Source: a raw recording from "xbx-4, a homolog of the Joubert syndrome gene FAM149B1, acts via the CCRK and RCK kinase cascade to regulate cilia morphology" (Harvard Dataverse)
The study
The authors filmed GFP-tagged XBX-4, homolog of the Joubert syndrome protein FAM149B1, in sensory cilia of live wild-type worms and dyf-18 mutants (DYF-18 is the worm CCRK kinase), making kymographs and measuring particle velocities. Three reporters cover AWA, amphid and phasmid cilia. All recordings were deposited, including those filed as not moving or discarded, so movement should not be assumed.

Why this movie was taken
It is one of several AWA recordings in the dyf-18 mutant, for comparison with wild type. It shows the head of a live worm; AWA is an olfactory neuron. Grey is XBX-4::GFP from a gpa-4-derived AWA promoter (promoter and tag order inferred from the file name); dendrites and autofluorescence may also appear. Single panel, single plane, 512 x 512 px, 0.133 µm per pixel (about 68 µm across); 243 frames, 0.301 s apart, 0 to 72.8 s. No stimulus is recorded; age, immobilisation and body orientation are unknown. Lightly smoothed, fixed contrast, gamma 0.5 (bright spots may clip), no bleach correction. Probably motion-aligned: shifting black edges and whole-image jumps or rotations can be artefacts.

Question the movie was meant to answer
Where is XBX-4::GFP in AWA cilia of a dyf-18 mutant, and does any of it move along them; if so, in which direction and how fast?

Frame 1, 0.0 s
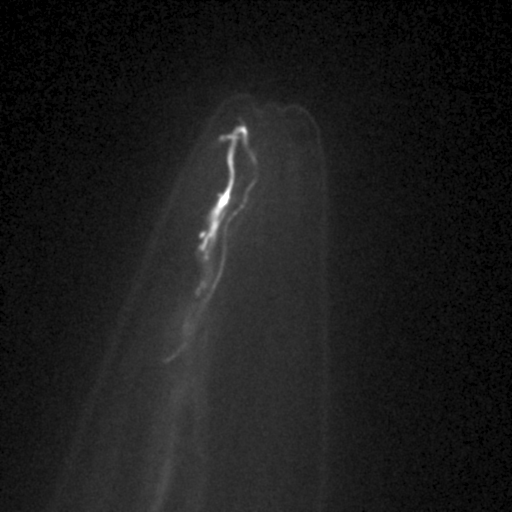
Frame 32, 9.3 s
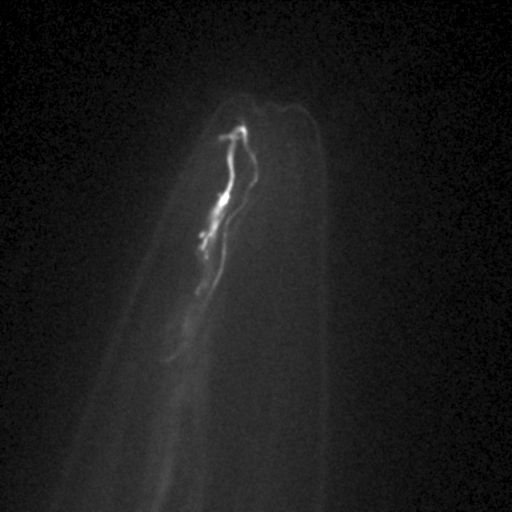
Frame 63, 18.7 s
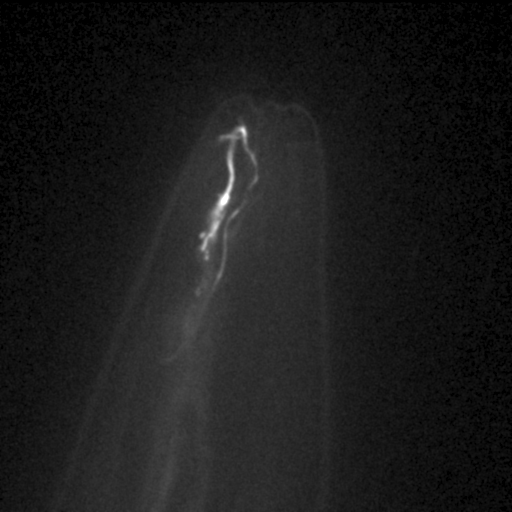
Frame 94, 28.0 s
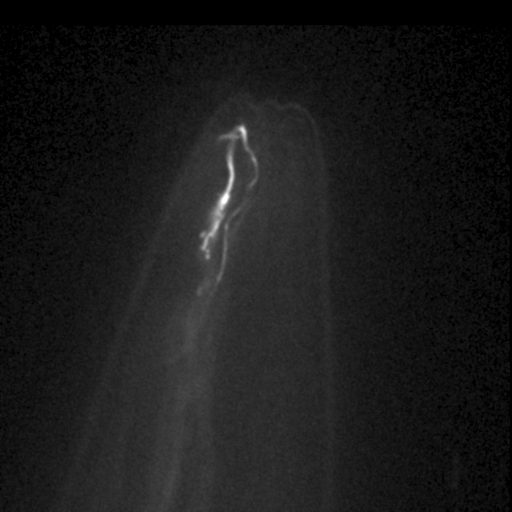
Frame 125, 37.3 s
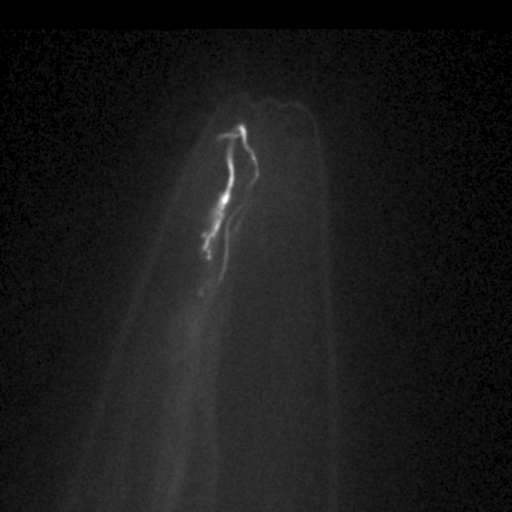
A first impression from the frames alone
The AWA cilium seems to reach the nose, turn around and run back as one transporting process. Particles run toward the nose in the trunk and toward the body past the hook. Both directions are outward if the base is at the thickened stretch, and head motion cannot produce opposite directions. That supports one looped axonemal path rather than two crossing cells. The thin process can be traced for about 35 µm at the start, though trains are followed for only about 23 µm past the hook. Overgrowth fits known CCRK/MAK length control. The turn just under the lips suggests that a cilium unable to stop growing is deflected by the nose or glial wall and grows back inside the sheath.

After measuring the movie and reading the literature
Overgrown worm cilium seems to turn back
In all four recordings of worms lacking the kinase DYF-18, particles travel from the nose back toward the body along a thin process, and in the one recording where the bend is sharp (one of four) they can be followed round it, which suggests that an overgrown smell-neuron cilium has turned back on itself.

The decisive test of one looped cilium, the same trains before and after the hook, came out negative in this movie: 0 of 6 window pairs matched (p 0.44-0.84), though trains match on the straight trunk and return limb. Membrane, base and glial markers do not exist in these data. The single-cilium reading of movie 008 is therefore an inference.

What is seen is still striking. Trains start at the thickened stretch, run noseward at 0.45 µm/s in the trunk, and run bodyward at 0.45-0.55 µm/s past the hook, reaching about 1.2 µm/s further on. Fluorescence is continuous through the hook early in the movie. If joined, the transporting path is about 33 µm from the thickening, 24 µm of it past the hook. The claimed 35 µm thin process is not secure, because the ridge fades at 44-47 µm and no trains are detected beyond 42 µm.

All four dyf-18 movies have a thin process with bodyward trains. A bend is visible without a gap in two. Only 004 (1 of 4) links the limbs: streaks pass round the bend, and with an intensity step masked, 4 of 7 window pairs match at the expected lag (p 0.004-0.035), three wider pairs do not, and none of 7 reversed-lag controls does. Movie 016 is suggestive but not significant (0 of 4), and 021 cannot be tested. Neither of two wild-type movies has a comparable process; 085 has paths of 12.6-14.1 µm and short recurved arcs, so some bending is normal.

Could processing create this? Drift in 008 is at most one pixel, and opposite simultaneous directions cannot come from alignment. Each 004 frame averages three raw frames and all movies are lightly smoothed; this blurs trains but cannot give them opposite directions. A single plane is a real risk: cilia at different depths can appear joined, and tilt shortens lengths and alters speeds. That is the main rival in 008 (about 16%). Trains quicken with distance in three movies but slow in 021.

I put one turned-back cilium at about 78% in 008. The cause is untested. The bend lies, by eye, about 4-6 µm short of the cuticle, a spur in 004 lies further forward, and wild-type branches curve in a similar place, so deflection by a wall is not supported.

The source paper was unreadable. The nearest paper opened, PMC9391949, states that dyf-18 loss elongates cilia and that DYF-5 inhibits AWA elongation. Overgrowth is known; what may remain is the turn-back with transport continuing round it, which unavailable papers may already show.

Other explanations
1. Two cilia, branches or cells overlapping at the hook in 008 (about 16%). For: trains unmatched across the hook; brightness step and extra branches there; the two AWA cells both carry the reporter. Against: equal speed on both sides, continuous early fluorescence; the second would need its base at the hook, close under the lips. Unlikely in 004.
2. Return limb is a dendrite or another cilium based at the far end, with trains retrograde (about 5%). For: far end lost in 008; bright blobs on the return limb in 016 and 004; the 1.5-1.8 µm/s beyond the 004 blob is fast for anterograde transport (established knowledge), and the match past that blob failed (p=0.22), so the part of 004 beyond the blob could be something else. Against: trains continue in the same direction on both sides of the blob and none set out from it; 0.5 µm/s past the 008 hook is slow for retrograde transport.
3. Drift, alignment or focus artefact (about 1%): drift at most 1 px in 008 and 004, 2-4 px in 016 and up to about 6 px in 021 (corrected). Opposite simultaneous directions cannot come from it.
4. Normal wild-type geometry: explains some bending (085 arc 7.4 µm; paths 12.6-14.1 µm) but not about 33 µm. Only 2 wild-type movies, and their branches leave the plane.

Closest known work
Nearest opened: PMC9391949 (Maurya & Sengupta 2022): states that loss of dyf-18 or dyf-5 elongates cilia, that DYF-5 inhibits AWA elongation and promotes branching, and that AWA lacks clear middle and distal segments. Same: overgrown, less branched cilium. Left as possibly new: the turn-back, and outward trains continuing round it; neither is in its text (images not available).
Not available: Maurya et al. 2019 (tried under PMC6482063, an id from memory), probably the primary AWA overgrowth report and able to show bent cilia; source paper PMC8692433.
Keyword passages only: PMC13126320 (AWA shape dramatically changed in xbx-4); PMC11593760 (wild-type AWA ends embedded in glia); PMC11217292 (dyf-5 loss gives excessively long cilia); PMC5846859 (no match).

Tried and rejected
35 µm thin process: not secure. Train matching across the hook in 008: negative, 0 of 6. 016 across its out-of-focus gap: 0 of 4 (p 0.367; 0.126, 0.375, 0.068). 004 wide pairs: p 0.251, 0.096, 0.185, 0.297; past the blob p 0.218. Hook to return limb in 008: p 0.261. The a check p=0.001 for 004 weakened to 0.035 for the same windows after masking the intensity step. Acceleration as a general rule: contradicted by 021. Wild-type train speeds: none resolved in 085 and 089 not kymographed, so no wild-type comparison. Left branch at the hook: 3.6 µm, weak. Cannot be run here: membrane, transition-zone and glial markers, z-stacks, electron microscopy.

